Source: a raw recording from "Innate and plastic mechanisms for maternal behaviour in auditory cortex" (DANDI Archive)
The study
Mouse pups away from the nest emit ultrasonic distress calls, and virgin females may learn to retrieve them while co-housed with a mother and litter. The authors image calcium in excitatory or inhibitory auditory cortex neurons of female mice during tones, recorded pup calls and calls morphed to be faster or slower. They ask how much of the cortex's sensitivity to calls is innate and how experience and oxytocin shape it.

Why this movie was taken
It is one of many recordings, collected to compare responses across call tempos, animals and stages of experience. This C57BL/6 female is a pup-naive virgin at baseline, before co-housing. In vivo two-photon imaging shows a calcium indicator (not named) in excitatory neurons; a cell brightens as calcium rises with firing. Calls morphed in inter-syllable interval were played, but sound times are not stored. The session label contains '61f', listed as a prototype call; its other numbers are not explained. One grey panel, 59.14 s, 232 frames about 0.26 s apart, from raw frames 934-1167 of 2020. A 3-frame running mean (0.8 s) blurs fast events. Contrast is fixed, gamma 0.7; motion and bleaching are uncorrected. Scale and orientation are unknown.

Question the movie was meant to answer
Which excitatory neurons, if any, change in brightness while morphed pup calls are played to a naive female, and when?

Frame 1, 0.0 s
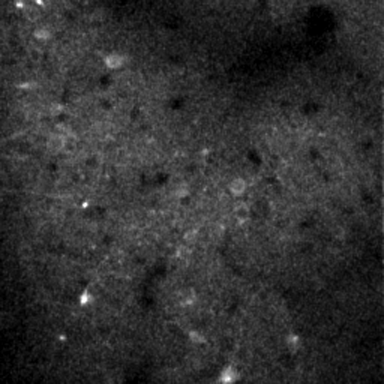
In this naive female's auditory cortex, excitatory neurons sit in a felt of dendrites and axons, the neuropil, which carries input from thalamus, neighbouring cortex and their own collaterals. When such a cell fires, voltage-gated channels admit calcium, the indicator binds it and the soma brightens; the signal then decays more slowly than the spikes, typically over hundreds of milliseconds to seconds. In other work, auditory cortex excitatory cells respond sparsely, and local inhibition sharpens their timing. Changing the interval between call syllables tests whether these cells already prefer a natural call rhythm before any maternal experience.

At the start most cells are dim, barely standing out from diffuse neuropil fluorescence, which fits low resting calcium. A few somata are visible as rings with dark centres, the pattern expected when the indicator stays in the cytoplasm and out of the nucleus. Some compact bodies are much brighter, one with a short process; they could be active, strongly expressing or unhealthy cells, and the smallest points may be processes cut across. One frame cannot separate these. The dark gaps and broad shaded band are probably blood vessels, with smaller ones perhaps unlabelled cells. Only a transient rise and fall will identify firing, and without sound times it cannot be assigned to a call.

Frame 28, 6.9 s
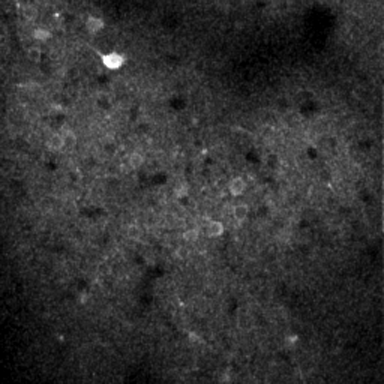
One excitatory neuron, beside the broad shaded band, starts firing strongly: barely above neuropil at 1.0 s, its soma is near saturation by 2.3 s. It stays lit but dimmer through 5.6 s, then brightens again by 6.9 s. That pattern suggests a burst, partial calcium clearance, then renewed spiking. Its process lights up with both peaks, probably because backpropagating spikes open dendritic calcium channels, though a small focal shift could also reveal it.

Activity is sparse and not synchronous. A neighbour and a small ring-shaped cell deeper in the field also appear by 2.3 s, with fine bright points elsewhere that are probably active processes. Another ring-shaped cell brightens only near 6.9 s. Meanwhile two initially bright cells in the opposite part of the field fade, one within about 2 s and the other more gradually. This makes decaying calcium likelier than the fixed strong expression or ill health I raised earlier. Most cells stay dim, and call-driven and spontaneous firing remain indistinguishable.

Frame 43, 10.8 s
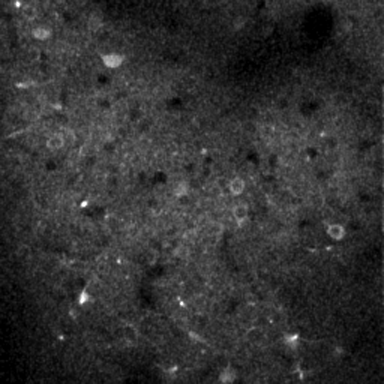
A small group of excitatory neurons fires together, and the neuropil brightens with it. The central ring-shaped cell that had begun brightening by 6.9 s climbs more than tenfold above its resting contrast and peaks near 7.7 s. A neighbour with a short process and two elongated structures toward the shaded band rise within about a quarter of a second of it. Over the same half second the neuropil across most of the field brightens by roughly a tenth. Near-simultaneous firing plus a neuropil rise fits a shared volley of input, possibly sound, because neuropil signal reflects many axons and dendrites at once. The central cell then falls by half in under a second, as after a brief burst.

The strongly active cell beside the shaded band does not share that time course. It dims steadily from 6.9 s to 10.8 s and its process fades, as expected if spiking tapers off while pumps and exchangers clear calcium. By 10.2 s another ring-shaped soma has risen alone, with beaded processes beside it. Two ring-shaped cells between these groups barely change, so their visibility probably reflects baseline indicator.

Deeper in the field, a cell with a thin process brightens from 7.7 s and remains lit. An isolated point reappears at about the same time, so a small focal shift may contribute there.

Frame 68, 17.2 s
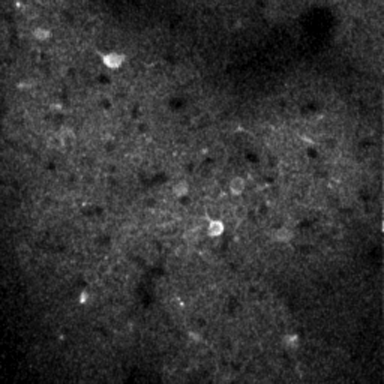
The same small group of excitatory neurons fires together a second time. The central cell, back at neuropil level by about 12 s, reappears at 16.6 s and flares along with its short process by 17.2 s. The soma with a short process and the two elongated structures that joined it near 7.7 s brighten with it, and the neuropil again rises by roughly a tenth. The interval between the two onsets is about 9.8 s. The ring beside the central cell barely changes, so local calcium entry explains the flare better than focus. A repeat by the same cells suggests common input, possibly a sound, although two events cannot establish a rhythm.

Other firing is not tied to the group. The ring-shaped soma that had risen by 10.2 s is faint by 11.8 s, as after a brief burst. A ring-shaped neighbour of the band cell flares alone near 12.3 s and clears over the next two seconds. The cell beside the shaded band stays dim through 15.1 s, then brightens sharply at 16.1 to 16.6 s, about half a second ahead of the group, and remains bright at 17.2 s.

The beaded processes near the earlier ring-shaped cell return at 15.1 s without its soma brightening, so focal drift may account for them as much as activity.

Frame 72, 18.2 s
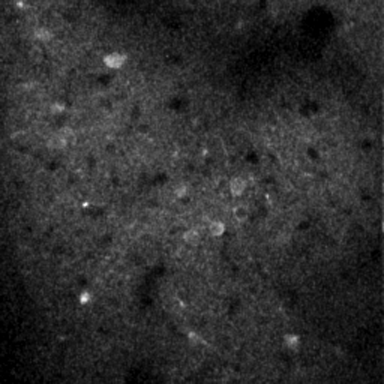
The group that flared together now comes down together, as spiking stops or slows and calcium is pumped out. The central cell stays near its peak until 17.4 s, then falls by half in under a second to a modest ring by 18.2 s, and its process fades with it. The soma with a short process and the two elongated structures fade over the same frames, and the neuropil returns to its earlier level. Parallel decay in several separate cells, at a pace like that after the flare near 7.7 s, fits calcium clearance after a shared burst better than loss of focus.

The cell beside the shaded band also dims and loses its process, but its soma stays well above neuropil, so calcium is probably still elevated there. Its slower fall suggests that it accumulated more calcium or is still spiking.

Some tissue movement overlaps the decline: a dark-centred ring emerges beside the central cell and another on its other side sharpens, though neither brightens much. A fine point farther from the central cell brightens by 17.7 s and persists; it could be an active process or one entering focus.

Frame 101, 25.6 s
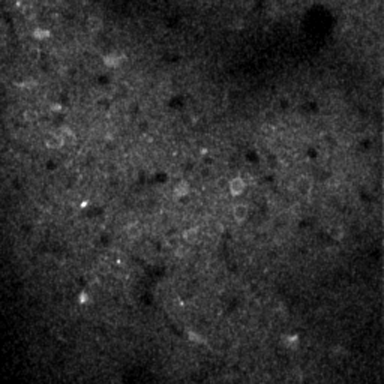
The neuron beside the shaded band probably fires once more, then quiets, and calcium clears from it over several seconds. Its soma and an adjacent process brighten at 19.5 s. The soma then dims from 20.7 s and is only modestly above neuropil by 25.6 s, while the process stays bright until 23.0 s and is gone by 24.3 s. A thin process usually clears calcium faster than a soma, so its lag suggests separate local activity, another cell's process or a focal shift.

A nearby ring-shaped cell peaks at 20.7 s and largely fades by 23.0 s, as after a brief burst, and a flat structure near the field's edge brightens with it. The central cell that flared earlier is lost in neuropil by 19.5 s. Its ring-shaped neighbour brightens at 24.3 s, then eases, while the ring beside that one stays faint, hinting at modest firing.

Isolated fine points vanish and return, one by 19.5 s and again at 25.6 s, so I would not count them as firing cells.

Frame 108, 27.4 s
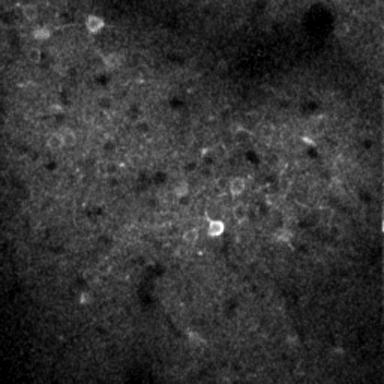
The central group fires together a third time, again about 10 s after its last onset. The central cell is lost in neuropil through 26.9 s, appears as a clear ring at 27.1 s and is near saturation by 27.4 s. Its short process brightens with it, as expected if spikes spread back into a dendrite. The elongated body, the soma with a short process and the fine process that accompanied the two earlier flares rise in the same frames, and the neuropil brightens by roughly a tenth. This time a ring-shaped soma near the shaded band joins them, climbing several-fold from 26.9 to 27.4 s. The same cells returning at a similar interval make independent spontaneous bursts unlikely and favour a recurring shared drive.

A small tissue shift accompanies the onset: isolated points dim or vanish by 26.1 to 26.6 s, and a cell deeper in the field then fades. But the ring beside the central cell hardly changes while the group rises many times over, so refocusing alone is a poor explanation. A repeated call, or arousal and movement set off by it, could supply the drive; without sound times these frames cannot choose.

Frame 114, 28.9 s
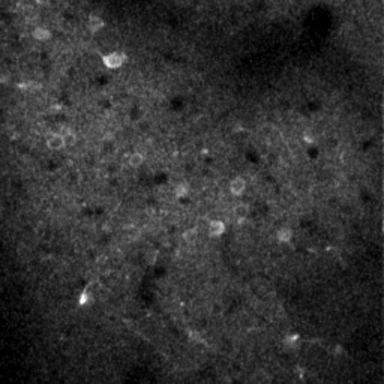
The central group quiets while another neuron starts firing. The central cell peaks near 27.6 s, falls by half in about a second to a modest crescent by 28.9 s, and loses its process by 28.4 s, consistent with spiking ending and calcium being cleared. Its companions come down with it: the elongated body and the soma with a short process are still visible but dimmer at 28.9 s, and the neuropil settles back. The ring-shaped soma near the shaded band, which had joined this time, fades sooner, to less than half by 28.4 s.

The ring's neighbour along the band, probably the cell that burst repeatedly earlier, climbs from 28.4 s and is bright with a short process by 28.9 s. It was silent through the group's flare and starts more than a second later, so it is unlikely to be driven in the same way.

A compact cell deeper in the field brightens from 28.2 s and another across from it, with a process, from 28.4 s. Two paired rings elsewhere sharpen and another emerges by 28.9 s, so tissue movement overlaps these rises. They are less secure than that of the band cell, whose soma was already visible before it flared.

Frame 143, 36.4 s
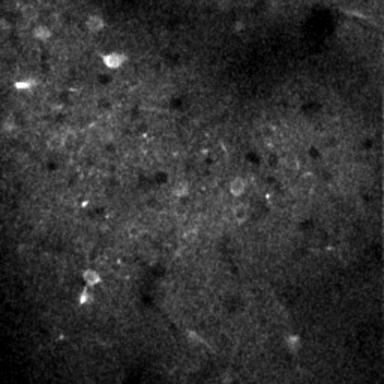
The neuron beside the shaded band completes one calcium cycle and fires a stronger burst. Its soma dims from 29.2 s to only modestly above neuropil by 33.8 s, as expected if spiking slows and calcium is cleared. It rises at 34.3 s and is saturated by 34.8 to 35.1 s with a long process lit, then at 36.4 s its soma is dimmer and the process has shrunk back. The extended process probably reflects calcium entry along a dendrite, though focus may add to it.

Its ring-shaped neighbour rises in the same half second, several-fold above its own dim level. The pair could share input, but fine processes and points also appear and vanish, so a focal shift may exaggerate both rises.

The central cell keeps fading through 30.2 s and is at neuropil level by about 31 s, so its burst has ended. It stays silent while the band pair fires, which separates the two activities. A ring-shaped soma beside the persistently bright compact cell emerges from 35.6 s and stands out at 36.4 s, while the compact cell barely changes, favouring a new burst. An elongated body near the field's edge also flares, but it could be entering focus.

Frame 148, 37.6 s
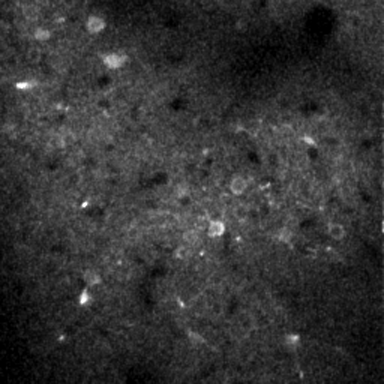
The central group fires together for a fourth time. The central soma is a faint ring at 37.1 s, clear at 37.4 s and brighter still at 37.6 s, and the elongated body, the soma with a short process and fine processes around it rise with it as the neuropil brightens. The four onsets, near 7.0, 16.8, 27.2 and 37.4 s, are 9.8 to 10.5 s apart. Such regularity in the same cells is hard to get from independent spontaneous bursts and points to a recurring drive, possibly a call played on a schedule. The ring beside the central cell barely changes, which favours calcium entry over focus. A point is lost and a distant ring emerges by 37.6 s, so movement may accompany the burst, and arousal or movement triggered by the same sound remains possible.

The neuron beside the shaded band does not join; it keeps dimming as calcium is probably cleared. Its neighbour brightens by 36.9 s with short processes, slightly ahead of the group, and stays lit, probably a modest burst. The ring-shaped soma beside the compact bright cell holds through 36.9 s, then dims quickly. The compact cell stays bright, so that fall probably includes calcium clearance, though a small focal shift could add to it.

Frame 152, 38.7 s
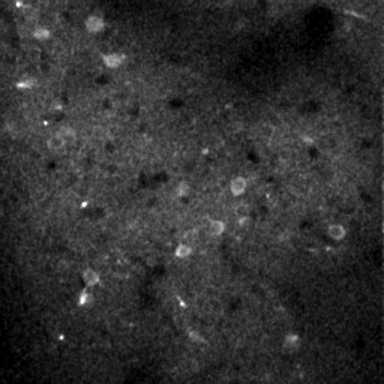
The central group's fourth burst ends while other cells brighten. The central neuron stays bright through 38.1 s, dims by 38.4 s and is a faint crescent by 38.7 s. Its fall, by half in under a second, matches the earlier ones, as expected if spiking stops and calcium is cleared. The elongated body and the neuropil come down over the same second, so the fading of fine structures around the central cell is probably the group clearing calcium together, with some tissue movement added.

Two neurons outside the group peak during this decline. A more distant ring brightens sharply from 37.6 s, peaks near 38.1 s and then eases. A soma near the central cell, barely visible at 37.6 s, rises from 38.1 s and is bright by 38.4 s. They follow the group by roughly half a second to a second, so they could be recruited by it or simply coincide.

Paired rings and a process near a dark vessel also emerge, so the focal plane has shifted slightly. The ring beside the compact bright cell, which had dimmed, partly returns by 38.7 s during this shift, and its brightness alone is therefore a poor guide to when it fires.

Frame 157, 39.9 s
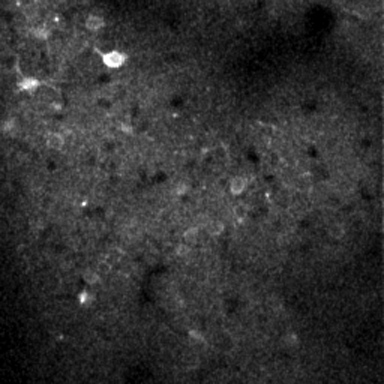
Two excitatory neurons begin bursts almost together as the preceding group fades. The cell beside the shaded band, probably the repeated burster, holds steady until 39.2 s, rises at 39.4 s and is near saturation by 39.9 s. Its dark centre persists, so the indicator still appears excluded from the nucleus, and its process lights up, as expected if spikes spread into a dendrite. A nearby soma barely changes, making this rise hard to explain by focus.

The second neuron, near the field's edge, changes from a bright tip on a diffuse body to a bright soma with several processes. Refocusing probably contributes, since isolated points and a short process fade meanwhile. The soma near the central cell fades over about a second, consistent with calcium clearance, but the distant ring's loss by 39.4 s may be focal.

Band firing again follows a central flare, as near 28 s, but it came first near 16 s, so a fixed sequence is unlikely.

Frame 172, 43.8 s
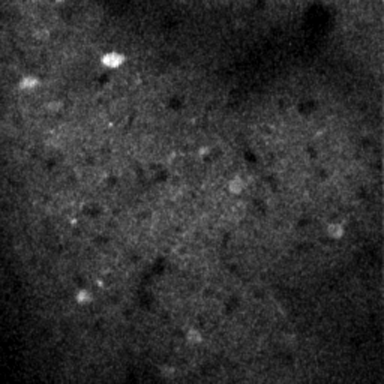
The two bursting neurons hold high calcium together for about 3 s, then begin to come down, probably after repeated spiking rather than one brief volley. The cell beside the shaded band loses its dark centre by 40.5 s and stays largely saturated through 42.5 s, but its saturated area halves by about 41.7 s and expands again by 42.2 s, so a second surge probably follows the first. It is moderately dimmer by 43.8 s. Its process shortens much earlier, from 41.2 s, as expected if a thin dendrite clears calcium faster, or if it slips out of focus.

The neuron near the field's edge brightens further by 40.5 s and keeps its soma and branching processes lit through 43.0 s, making real activity likelier than refocusing alone. By 43.8 s its soma is much dimmer and the processes are gone.

The tissue itself moves during this interval: the field slides sideways, most around 42 s, and cells that had kept a steady brightness blur and fade toward 43.8 s. A mid-field ring has become a filled disc. The edge neuron's drop and the emergence of a distant ring-shaped cell from 43.0 s are therefore uncertain. The central group stays silent throughout, so movement of this size does not by itself light it up.

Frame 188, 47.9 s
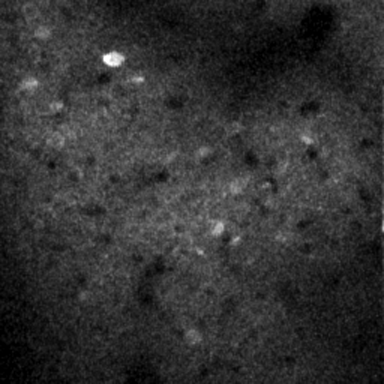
The central excitatory neuron begins a fifth flare, close to 10 s after its previous onset, as before. Its soma is lost in neuropil through 47.1 s, then stands out with nearby short processes by 47.9 s as the elongated body, one of its regular companions, emerges and the neuropil starts to brighten. That regularity makes independent spontaneous bursts unlikely and strengthens the case for a recurring drive. The tissue has been displaced and blurred since about 43 s without the group appearing, so displacement alone does not produce the flare. A movement set off by sound could still accompany a call-driven burst.

The cell beside the shaded band loses roughly half its brightness by 45.1 s, then returns to saturation by 46.6 s and eases by 47.9 s, probably renewed spiking before calcium had fully cleared. A short process beside it appears at 44.5 s and persists.

Several dim or lost cells are better explained by focus. The neuron near the field's edge fades until 45.8 s, then partly recovers, and a compact deeper cell dims progressively until it is nearly gone by 47.9 s. A soma that had been steady from the start is almost lost over the same seconds, so these falls need not mean calcium clearance.

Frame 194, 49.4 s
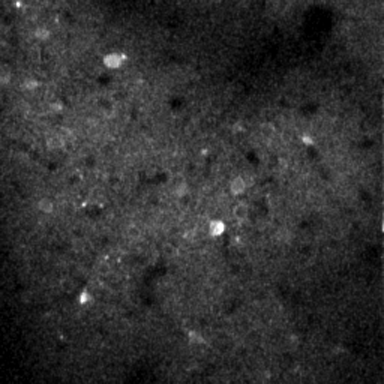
The central group fires its longest-lasting burst so far, with a peak comparable to that near 27.6 s. The central soma climbs from 47.9 s, is near saturation from 48.4 to 48.9 s with a process lit up and its dark centre lost, and is only partly dimmer by 49.4 s. The process fades first, as expected if thin dendrites clear calcium faster. The elongated body and branching processes nearby rise and fall with it, and the neuropil brightens by about a seventh around 48.4 s. A larger response could mean more spikes to a different call tempo, or ordinary trial-to-trial variation; its trigger is not recorded.

The tissue returns toward its earlier plane in these same seconds. Paired rings, isolated points and a previously steady soma reappear, and a compact deeper cell, very faint at 47.9 s, rises from 48.6 s and stays bright from 48.9 s with a faint thin process by 49.2 s. Its return therefore probably owes much to focus, and I would not count it as recruited by the group.

The cell beside the shaded band dims from 46.9 s onward and shows no response to the group's burst, consistent with calcium clearance. The point appearing beside it at 49.4 s may be a process entering focus.

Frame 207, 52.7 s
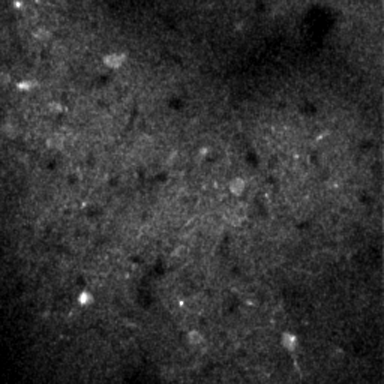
The central excitatory neuron finishes its burst and clears calcium at its usual pace. Its soma fades steadily, from bright at 49.4 s to modest by 50.4 s and faint by 51.2 s, while the paired rings beside it persist. It loses half its brightness in about a second, much like its earlier declines, so those too were probably calcium pumping plus slow indicator unbinding rather than loss of focus. The elongated body that flared with it fades alongside. The cell beside the shaded band dims more slowly, perhaps because some spiking continues or more calcium had accumulated.

From 50.2 s, a soma with a short process appears beside the compact deeper cell, which stays bright. It peaks near 50.7 s and fades by 51.2 s, probably a brief burst that its neighbour did not share.

By 52.7 s, two cells near opposite edges of the field have flared, one along a long process. The central group does not join them. One paired ring blurs, and new points and fibres emerge together, so tissue movement may exaggerate both rises.

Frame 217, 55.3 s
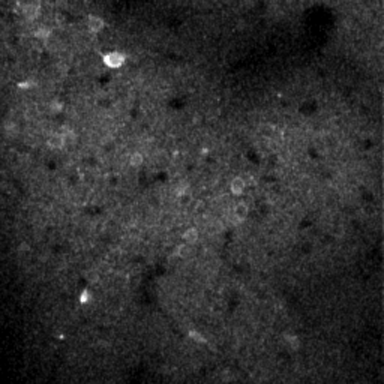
The neuron beside the shaded band probably fires a new burst. Its soma is a modest filled shape through 54.0 s, begins rising by 54.5 s and more than doubles to a bright rim around a dark centre by 55.3 s, with a short process lit, as expected if spikes open calcium channels in soma and dendrite. The rise is under way before several rings emerge and the paired rings sharpen at 55.3 s, so refocusing alone is unlikely to explain it. But the tissue is unsteady in this interval, so the size of the rise is uncertain.

The neuron with the long process fades by 54.0 s, partly recovers at 54.5 to 54.8 s, then nearly disappears. The persistently bright compact cell and the cell at the opposite edge change in step with it, peaking near 53 and 54.5 s, so tissue movement probably produces much of that fluctuation, on top of any calcium clearance. Coincident drive is therefore a weak explanation for the joint flare at 52.7 s. The neuropil also brightens near 53.3 s while the central group stays silent, which shows that a neuropil rise alone, without its cells, need not mark the group's drive. A thin process and a point near it brighten at 53.3 to 53.5 s and vanish by 54.0 s, either brief activity or passage through focus.

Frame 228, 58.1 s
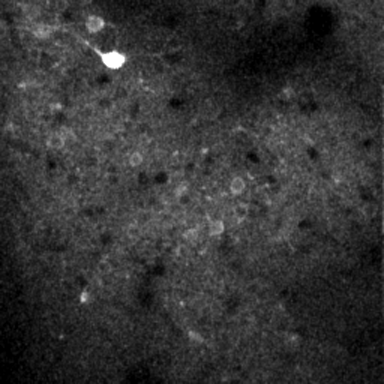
The central group begins a sixth flare as the neuron beside the shaded band fires more strongly. The central soma, lost in neuropil through 57.6 s, stands out with a short process at 58.1 s, again about 10 s after its last onset. Its companions, the elongated and fine processes and the soma with a short process, begin to rise too, and the neuropil brightens by about a tenth. Six onsets at 9.8 to 10.6 s intervals favour a recurring drive, possibly sound, over independent spontaneous bursts. A distant ring emerges as well, so tissue movement still contributes. But that ring was equally visible at 55.3 s without the central cell, making calcium entry likelier.

The band neuron dims at 55.8 s while rings blur and the compact bright cell widens, so this is probably focus loss, not clearance. It recovers by 56.8 s, starts a steep rise by 57.6 s, slightly ahead of the central cell, and is saturated at 58.1 s with a long process lit, consistent with renewed spiking reaching a dendrite. Its ring-shaped neighbour brightens as well, suggesting shared input or refocusing. The band neuron has flared both before and after the central group and has missed some of its bursts, so its firing is not simply part of the group's response.

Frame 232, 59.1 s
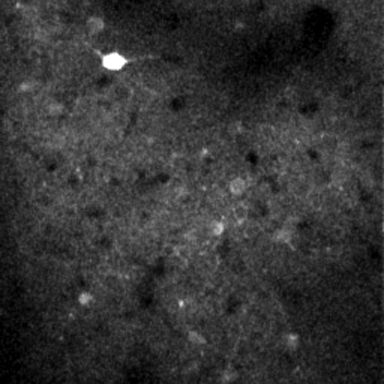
The central group's sixth flare is modest, while the neuron beside the shaded band keeps its calcium high. The central soma brightens from 58.1 s to a peak near 58.6 s, weaker than its earlier flares, while the distant ring and its ring-shaped neighbour hold steady, so this rise probably reflects calcium entry. A diffuse soma with a process near it, its regular companion, brightens by 58.4 s and is still lit at the end, and the neuropil stays raised. The central process is lost by 58.9 s and its soma shrinks to a bright crescent by 59.1 s. Tissue movement overlaps this fall, since the distant ring vanishes from 58.6 s and the neighbour fills into a disc, and the recording ends before the decline is complete.

The band neuron stays saturated throughout, probably still spiking. One process shortens as another emerges opposite it from 58.9 s, more likely refocusing than calcium spreading between dendrites. Its ring-shaped neighbour fades during the same shift, weakening the case for shared input between the two.

The recording ends with sparse activity and a small group of cells recurring about every 10 s. That timing suits sounds played on a schedule, but only sound times could show that calls drive it.

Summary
Excitatory neurons admit calcium through voltage-gated channels when they spike, and the indicator brightens until pumps and exchangers clear it. In this naive female's auditory cortex, most neurons stayed near neuropil level, and two kinds of activity stood out. A small group, centred on one neuron with at least three nearby companions, flared together six times, peaking near 7.7, 17.2, 27.6, 37.9, 48.9 and 58.6 s. Onsets were 9.8 to 10.6 s apart, the neuropil brightened by roughly a tenth each time, and the central cell fell by half in about a second. The neuron beside the shaded band, probably a large vessel, was the brightest but kept no such schedule. It flared near 2.3, 6.9, 16.6, 20, 29.2, 35.1 and 55.3 s, held high calcium from about 39.9 to 43.8 s, rose again by 46.6 s, and was saturated at 59.1 s. Processes lighting with the soma suggest that spikes spread into dendrites. Tissue movement, most sustained from about 40 to 48 s, makes fine points and several faint cells unsafe to count as active.

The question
The movie answers this partly. It shows which neurons change and when. The central group's six joint flares are the best candidates for call responses: no such locking appears at other phases of the 10 s cycle, and the cells stay dark at other moments when the surrounding tissue looks most alike. Most of the other recordings of this kind, including some from other mice, also contain brightening locked to a cycle of about 10.2 s, less clearly in one, which points to a shared playback schedule rather than one animal's rhythm. The band neuron fired before some flares, after others and missed some, so its activity looks mostly unlocked. Without sound times, the link to calls is an inference, and neither a call response nor a tempo preference can be proved.

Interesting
The group's flares varied in size, by about twofold in the central cell. Different call tempos could do this, but in other work repeats of one sound also recruit varying ensembles in auditory cortex (PMC12685297). I am confident of the recurrence, moderately confident that sound sets its timing, and unsure of the cause of the variation. Logged sound times and tempos, many repeats and silent trials would test it.

Some flares came with small tissue shifts. Sounds can trigger whole-body twitches in mice that resemble spontaneous ones (PMC13326863), so a call might drive the cells, a movement, or both. Movement alone is a poor explanation, because larger displacement near 43 s left the group dark. Motion tracking and a calcium-independent second label would separate these.

The band neuron's calcium fell about half as fast as the central cell's and often stayed high for seconds. This could mean sustained spiking, or poor clearance from indicator overexpression or ill health. I am confident of the prolonged signal, unsure of its cause. Cell-attached recording and repeat imaging on later days would test this.

The paired ring-shaped cells near the central neuron stayed mostly steady through its bursts, although one brightened on its own near 24.8 s. Neighbours may receive different input or inhibition, or prefer other sounds. Mapping each cell's tuning after motion correction would show which.

